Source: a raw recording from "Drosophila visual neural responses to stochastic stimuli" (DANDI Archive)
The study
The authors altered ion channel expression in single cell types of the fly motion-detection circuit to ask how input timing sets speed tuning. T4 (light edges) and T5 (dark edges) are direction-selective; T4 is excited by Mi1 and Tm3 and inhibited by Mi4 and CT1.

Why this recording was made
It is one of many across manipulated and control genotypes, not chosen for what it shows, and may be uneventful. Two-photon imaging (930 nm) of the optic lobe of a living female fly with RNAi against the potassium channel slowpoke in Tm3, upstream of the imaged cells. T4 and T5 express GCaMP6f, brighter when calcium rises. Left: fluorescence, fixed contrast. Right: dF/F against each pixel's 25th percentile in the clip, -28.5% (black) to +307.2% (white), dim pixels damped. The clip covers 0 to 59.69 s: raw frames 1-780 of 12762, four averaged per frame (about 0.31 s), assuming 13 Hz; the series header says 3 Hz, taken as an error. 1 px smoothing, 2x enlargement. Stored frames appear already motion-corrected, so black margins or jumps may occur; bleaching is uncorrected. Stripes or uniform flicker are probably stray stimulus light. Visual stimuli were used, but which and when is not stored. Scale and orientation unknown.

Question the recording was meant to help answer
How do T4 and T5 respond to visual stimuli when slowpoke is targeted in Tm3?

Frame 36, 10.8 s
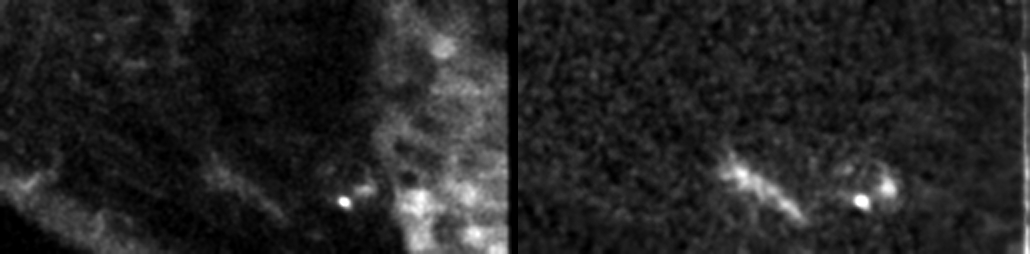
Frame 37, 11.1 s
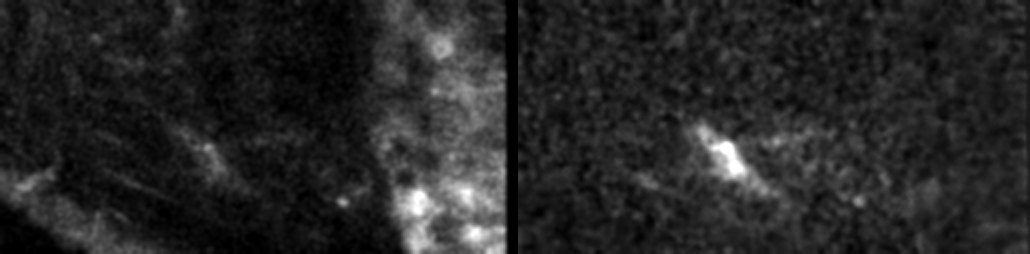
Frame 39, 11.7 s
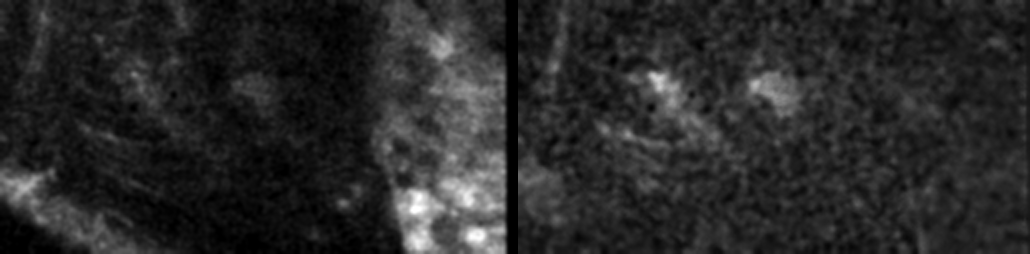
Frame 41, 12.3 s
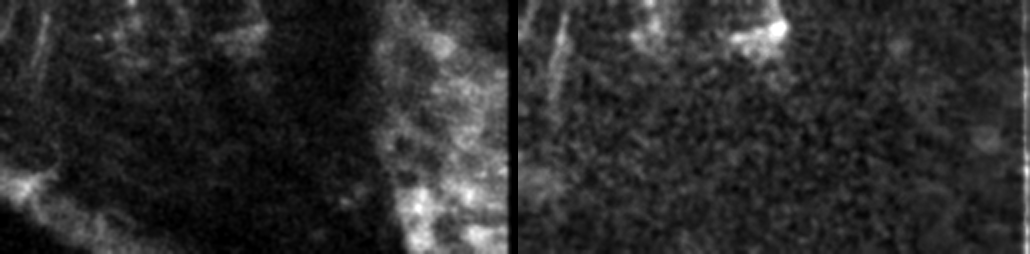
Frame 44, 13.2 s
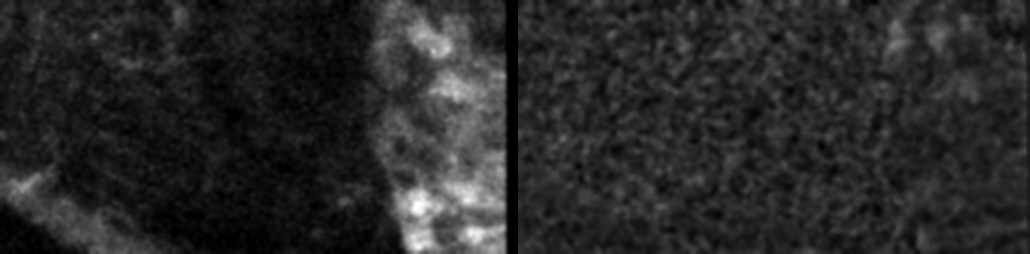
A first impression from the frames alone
Individual neurites differ in their preference for the two inferred light-edge directions, and one spot answers both. The long oblique process is strong in both outbound light waves (10.8 to 11.4 and 59.1 to 59.4 s), but in the return wave only a diffuse glow appears in its region at 35.1 s. The tangle and short bar are much stronger on the return (34.5 to 35.1 s) than the patch and bar lit in the same area outbound. The compact spot beside the neuropil responds strongly in both directions. T4 cells are known to be direction selective, so opposite preferences in neighbouring neurites would suggest that some selectivity remains with Tm3 slowpoke knocked down. The spot could be a bundle of axons of different subtypes or a poorly selective cell. A change caused by the knockdown is possible but untested.

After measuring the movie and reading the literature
Neighbouring fly motion-detector strips prefer opposite light-edge directions
In one fly, a strip of motion-detecting nerve endings lit up strongly on both sweeps of a light edge one way and weakly on the single sweep back, a small bar beside it did the reverse, and other sites answered both ways, which fits the known layered map of motion directions but does not test the genetic change.

T4 and T5 subtypes each prefer one cardinal direction and project to their own lobula plate layer (PMC5582866), so neighbouring sites with opposite preferences are expected. The first reader saw such sites in a fly with slowpoke RNAi in Tm3, and one spot answering both ways.

What cannot be tested comes first. There are no stimulus logs, layer markers or matched controls, and only one return sweep. True directions, layer identity, repeatability of the return preference and any effect of the knockdown are therefore untested.

What is seen: stray light marks three light edges and two dark ones. Pixels shared between light waves reverse their order from wave 1 to 3 (-0.89) and keep it from 1 to 5 (+0.90). In this one fly, the lower oblique strip, outlined from wave 5, is strong on 2 of 2 outbound sweeps and weak on 1 of 1 return sweep (291 and 57 in waves 1 and 3). The small bar does the opposite, though it was picked from the return sweep.

Three corrections follow. The strip is not shown to be one neurite: its segments peak and fade in order, as terminals on a retinotopic map would, although over only two to three averaged frames. The tangle is not strongly selective; in regions drawn from dark-edge waves, 51-64% of its pixels answer both ways. The spot does respond both ways, within 2 pixels, but its peaks are clipped, so its balance is unknown.

Some measurements oppose a tidy two-layer picture. In the main movie, outbound and return areas overlap more than randomly shifted ones (0.34 against 0.10), and a line barely separates them (AUC 0.69 and 0.55). A line along the whole band is active on the return too. Three of five other movies, two RNAi and one control, do show opposite zones side by side; one control is mixed and one shows none. In the mixed control the last sweep matches the return.

Processing could contribute in part. Averaging four raw frames blurs order and merges neighbours; maximum projection over a moving wave makes separate segments look like one long process; 8-bit clipping hides the spot's balance; and the clip's end truncates wave 5. None of these easily makes the strip prefer outbound in both sweeps, and registration moved the image by half a pixel or less.

The likeliest reading is ordinary T4 subtype terminals, mixed where they overlap, with the spot an unresolved bundle. PMC5047565 already maps directions onto terminal sublayers. What is left as new is an anecdote from one RNAi fly.

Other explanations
(a) Single neurite(s) with individual preference: about 12% for the strip. For: linear outline. Against: segments peak in order and fade separately, but over only 2-3 averaged frames.
(b) Focus or motion changes: about 4%. Against: shifts at most 0.5 px and the strip recovers in wave 5. Brief axial shifts were not measured.
(c) Adaptation or unequal stimuli: about 4%. Against: bar and strip have opposite preferences in the same sweeps.
(d) Spot is one poorly selective cell: about 25%. For: centroid constant within 2 px. Against: clipped, unresolved, with a selective spot 11 px away.
(e) Lost selectivity in the spot caused by Tm3 slo RNAi: 3%. Share of light-responsive pixels answering both ways: RNAi 32%, 1%, 7%; controls 50%, 59%, 3%. This shows no excess, but planes, brightness and genotype backgrounds are unmatched, so it is not a test of the knockdown.

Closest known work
Nearest: PMC5047565 (opened, passages): two-photon GCaMP5 imaging of T4/T5 terminals; cardinal directions activate specific lobula plate sublayers, and selective and non-selective regions are described for diagonal motion. Same: direction map in terminals. Differs: gratings, no Tm3 slo RNAi.
PMC5582866 (opened, passages): states that the T4 and T5 subtypes project to four layers by direction, citing Maisak et al. 2013.
PMC13211874 (opened, passages): uses moving ON and OFF edges to pick out T4/T5 terminals; blocking C2 and C3 affects direction selectivity. Same assay type, other manipulation.
PMC6361130, PMC5997761 (not opened; abstracts): subtype and layer identity.
Left as new: only an anecdote, one Tm3 slo RNAi fly with a selective strip.

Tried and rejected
Measurements against my reading: waves 1 and 3 overlap above the shift null in main (0.34 vs 0.10), other4 (0.59 vs 0.11) and other5 (0.69 vs 0.20), and are not below it in other2, other3 and other6; the null also breaks shared anatomy, so it is only a rough guide. Linear separation is poor in main (0.69/0.55) and other5. A line drawn along the whole oblique band, which also takes in tissue beside it, is active on the return (72 of 136 positions, mean peak 166, against 87 and 200 in wave 1), and its wave 4 and 5 position fits are poor (r 0.36, -0.26), so the preference holds for the lower strip ROI, not the whole band. Whole-map correlations of waves 1-5 are 0.24 main, 0.67 other2, -0.02 other3, -0.35 other4, 0.12 other5, -0.37 other6; those of 3-5 are higher in other3 (0.00), other4 (0.29), other5 (0.40) and other6 (0.46). In other4, wave-5 pixels lean to return (median index -0.20). Dropped: a genotype comparison, and the dark-edge preference of the strip (133 in wave 2, 33 in wave 4, one sweep each).

